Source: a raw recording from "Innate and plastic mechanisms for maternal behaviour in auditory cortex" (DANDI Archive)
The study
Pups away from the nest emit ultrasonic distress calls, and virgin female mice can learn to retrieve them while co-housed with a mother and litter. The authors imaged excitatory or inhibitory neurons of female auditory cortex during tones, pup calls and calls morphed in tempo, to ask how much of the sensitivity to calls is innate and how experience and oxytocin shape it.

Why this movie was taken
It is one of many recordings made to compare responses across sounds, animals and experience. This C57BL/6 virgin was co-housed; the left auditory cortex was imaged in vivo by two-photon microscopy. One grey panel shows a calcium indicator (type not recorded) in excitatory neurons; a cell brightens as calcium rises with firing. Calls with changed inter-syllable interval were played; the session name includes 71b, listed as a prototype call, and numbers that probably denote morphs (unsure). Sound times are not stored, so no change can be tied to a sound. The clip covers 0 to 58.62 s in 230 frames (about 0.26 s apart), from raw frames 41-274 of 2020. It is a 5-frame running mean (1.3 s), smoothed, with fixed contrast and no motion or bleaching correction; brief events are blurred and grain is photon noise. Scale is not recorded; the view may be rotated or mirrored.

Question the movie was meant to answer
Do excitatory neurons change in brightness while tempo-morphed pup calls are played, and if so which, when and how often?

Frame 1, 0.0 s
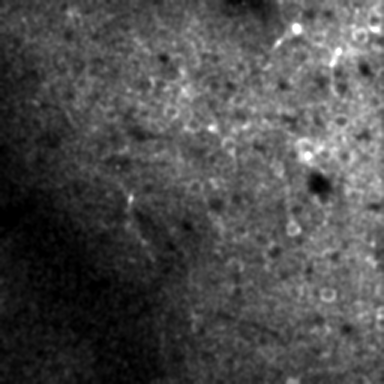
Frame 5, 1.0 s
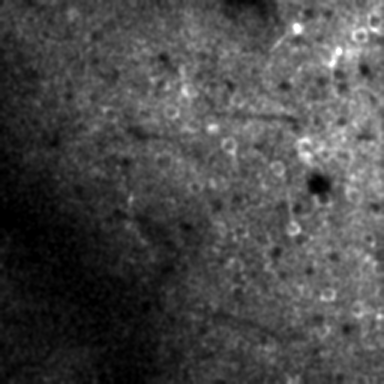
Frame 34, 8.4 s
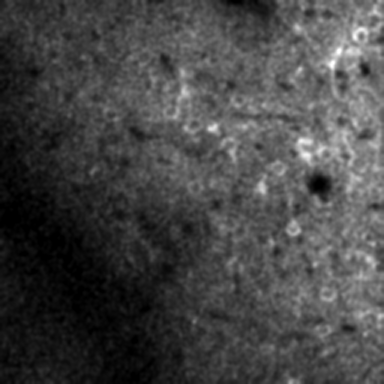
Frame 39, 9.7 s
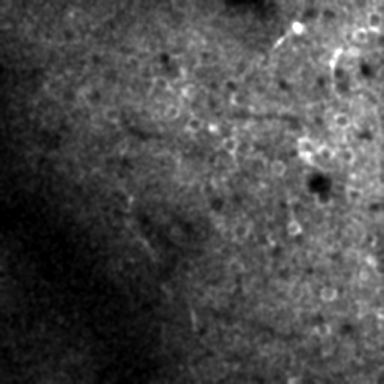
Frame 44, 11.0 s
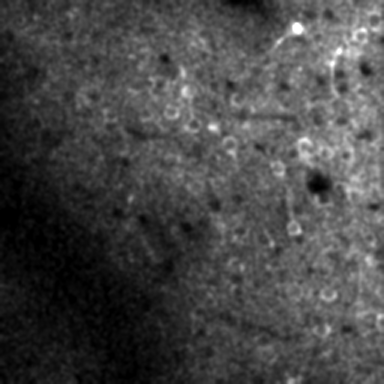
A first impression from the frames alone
Shared rises and tissue shifts recur about every 10.4 s. Seen: the upper soma and neuropil are bright at the start and peak again near 10.3 and 20.8 s. The notes do not list it, but the soma is also a clear spot at 31.7 s after being almost absent at 31.0 s, and it is visible again at 42.5 s. The lateral slide (from 41.2 s) and a smaller shift (52.2-52.7 s) fall near the next two steps of the same spacing, about 40-41 raw frames. Known: cortical arterioles can show vasomotion near 0.1 Hz, which can move tissue and alter brightness. Inference: a regular trial clock driving sound responses, startle or movement, slow vasomotion or arousal, or a periodic acquisition effect could each explain this. If it is the trial clock, the missing sound times might be partly recoverable. Against it, there are only about five intervals, the later events differ in kind, and the soma is not evident near 52 s.

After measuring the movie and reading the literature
One neuron seems to follow a hidden clock
In one mouse, all six strong flashes of a single auditory-cortex neuron, spread over three recordings, fell near steps of a 40-frame (10.2 s) clock, which suggests but does not prove that it was answering regularly timed sounds whose times were not stored.

No sound times are stored, the source's Methods could not be opened and the full raw frames were not available, so the claim's decisive test could not be run. What follows is inference from one mouse.

A small bright neuron at the top of the field flares repeatedly, with half-rises at 9.2, 20.2, 31.2, 40.2, weakly 50.2, and 57.6 s. The faint flare near 31 s is visible. Autocorrelation near 10.5 s is 0.44 against a red-noise level of 0.17, but intervals vary and this clip alone cannot tell 40 frames from 43. Neuropil accompanies the cell near 10 and 20 s, not reliably later. The tissue slide at 41 s is a single event, not part of a rhythm.

The informative test is the same soma in two other recordings of this mouse, not used to choose the rhythm. Counting frames from each raw file's start, its rises keep the same place in a 40-frame cycle: p 0.004 and 0.009, pooled 0.0001, and at or below 0.024 with any one step removed. Over the three recordings, 6 of 6 strong rises fall near grid steps, 3 of them held out, though about 11 of 17 steps draw no strong rise. A second cell rises at 523, 603 and 723 in the pitch recording, yet its strong rises in the other two are off-grid: 3 of 5 overall.

Phase kept across separate files argues against a free-running vascular or arousal rhythm. Three recording lengths equal 20 plus multiples of 40 frames, but a fourth does not. The 5-frame running mean cannot make such a cycle; the dark corner does not rise with the cell.

Against a broad claim, the census of detected cells shows no excess at the grid phase in the two held-out recordings, where other phases do as well or better. Burst timing gives nothing, neuropil results depend on the method, and 0 of 3 other mice confirm it. So this concerns one neuron, perhaps two, in one animal.

I put a hidden trial clock at 80%, with direct hearing more likely than a sound-triggered twitch or arousal; both are known and no behaviour was filmed. Fixed-interval playback is routine: the nearest opened paper uses 5 s between vocalisation syllables, and call responses are the source's own subject. The biology is therefore ordinary. What remains is practical: trial times for this animal may be partly recoverable, and folding the complete recordings at 40 frames would settle it.

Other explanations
Spontaneous or arousal-linked firing with chance alignment, including my choice of cells: about 13%. For: many EV30 events are off-grid and the census shows no population lock. Against: held-out p 0.0001 for a cell chosen in advance, surviving removal of any step.
Sound-triggered arousal or twitch: 25%, within the clock reading. For: sounds evoke stereotyped movements; step size raised at grid times in this clip, p 0.017. Against: not raised in the other five. No behaviour was filmed.
Focus shift bringing the soma into view: about 3%. Against: rises at 20.2 and 31.2 s with almost no lateral displacement. Axial motion is untested.
Vasomotion near 0.1 Hz: about 2%. For: typical period. Against: a free-running rhythm should not keep phase with the frame counter of separate files; vessel area autocorrelation is at most 0.15 and its correlation with neuropil is -0.17. This vessel measure had no positive control, so it is weak.
Acquisition effect every 40 frames: about 2%. Against: cell-specific, many steps skipped, dark corner does not rise.

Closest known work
Nearest opened: PMC11538960 (passages), two-photon imaging of mouse auditory cortex with vocalisation syllables repeated 10 times at a fixed 5 s interval. Same: clocked sounds and excitable cells answering them. Differs: young mice, known sound times. Left as new: only that a probable 40-frame grid can be read back from EV30 recordings lacking sound times.
PMC13326863 (opened, passages): auditory cortex cells with spontaneous and sound-evoked whisker twitches; same sound-or-movement ambiguity, but behaviour and sound times known.
PMC9905016 (opened, passages): sounds evoke stereotyped small movements; visual cortex.
PMC11023696 (opened, passages): vasomotion near 0.1 Hz; vascular.
PMC13321355 (opened, passages): infant cries brain-wide; no trial-timing result.
PMC8387235 (opened): no matching passage.
PMC7677212 (source): tried, not openable.

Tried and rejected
Needed and not possible: stored sound times, the source's Methods, and the full raw frames (only 230-232 frames of each were available).
Came out against: patch-burst timing does not favour 40 frames (rank 25-34 of 36); main-clip neuropil does not (rank 15, p 0.63); unrestricted neuropil scan of the five other movies ranks 40 only 24 of 140, although the shared-phase Fourier test ranks it first, so neuropil evidence depends on method; per-cell interval enrichment is 1.29 over all movies and 1.22 in other mice; NV43 cells repeat 130-131 frames apart, not a multiple of 40; cell census shows no excess at the grid phase in held-out EV30 movies; patch-level phase 0 ranks 6 and 7 in two other mice.
Rejected: periodic tissue motion. Normalised phase correlation jumped in x and was replaced; a check failed on a library argument.
Processing: the 5-frame running mean blurs onsets by about 2 frames and cannot create a 40-frame period or align separate files. The 59 s excerpts may have been chosen for activity, which could flatter the response rate but not the phase.

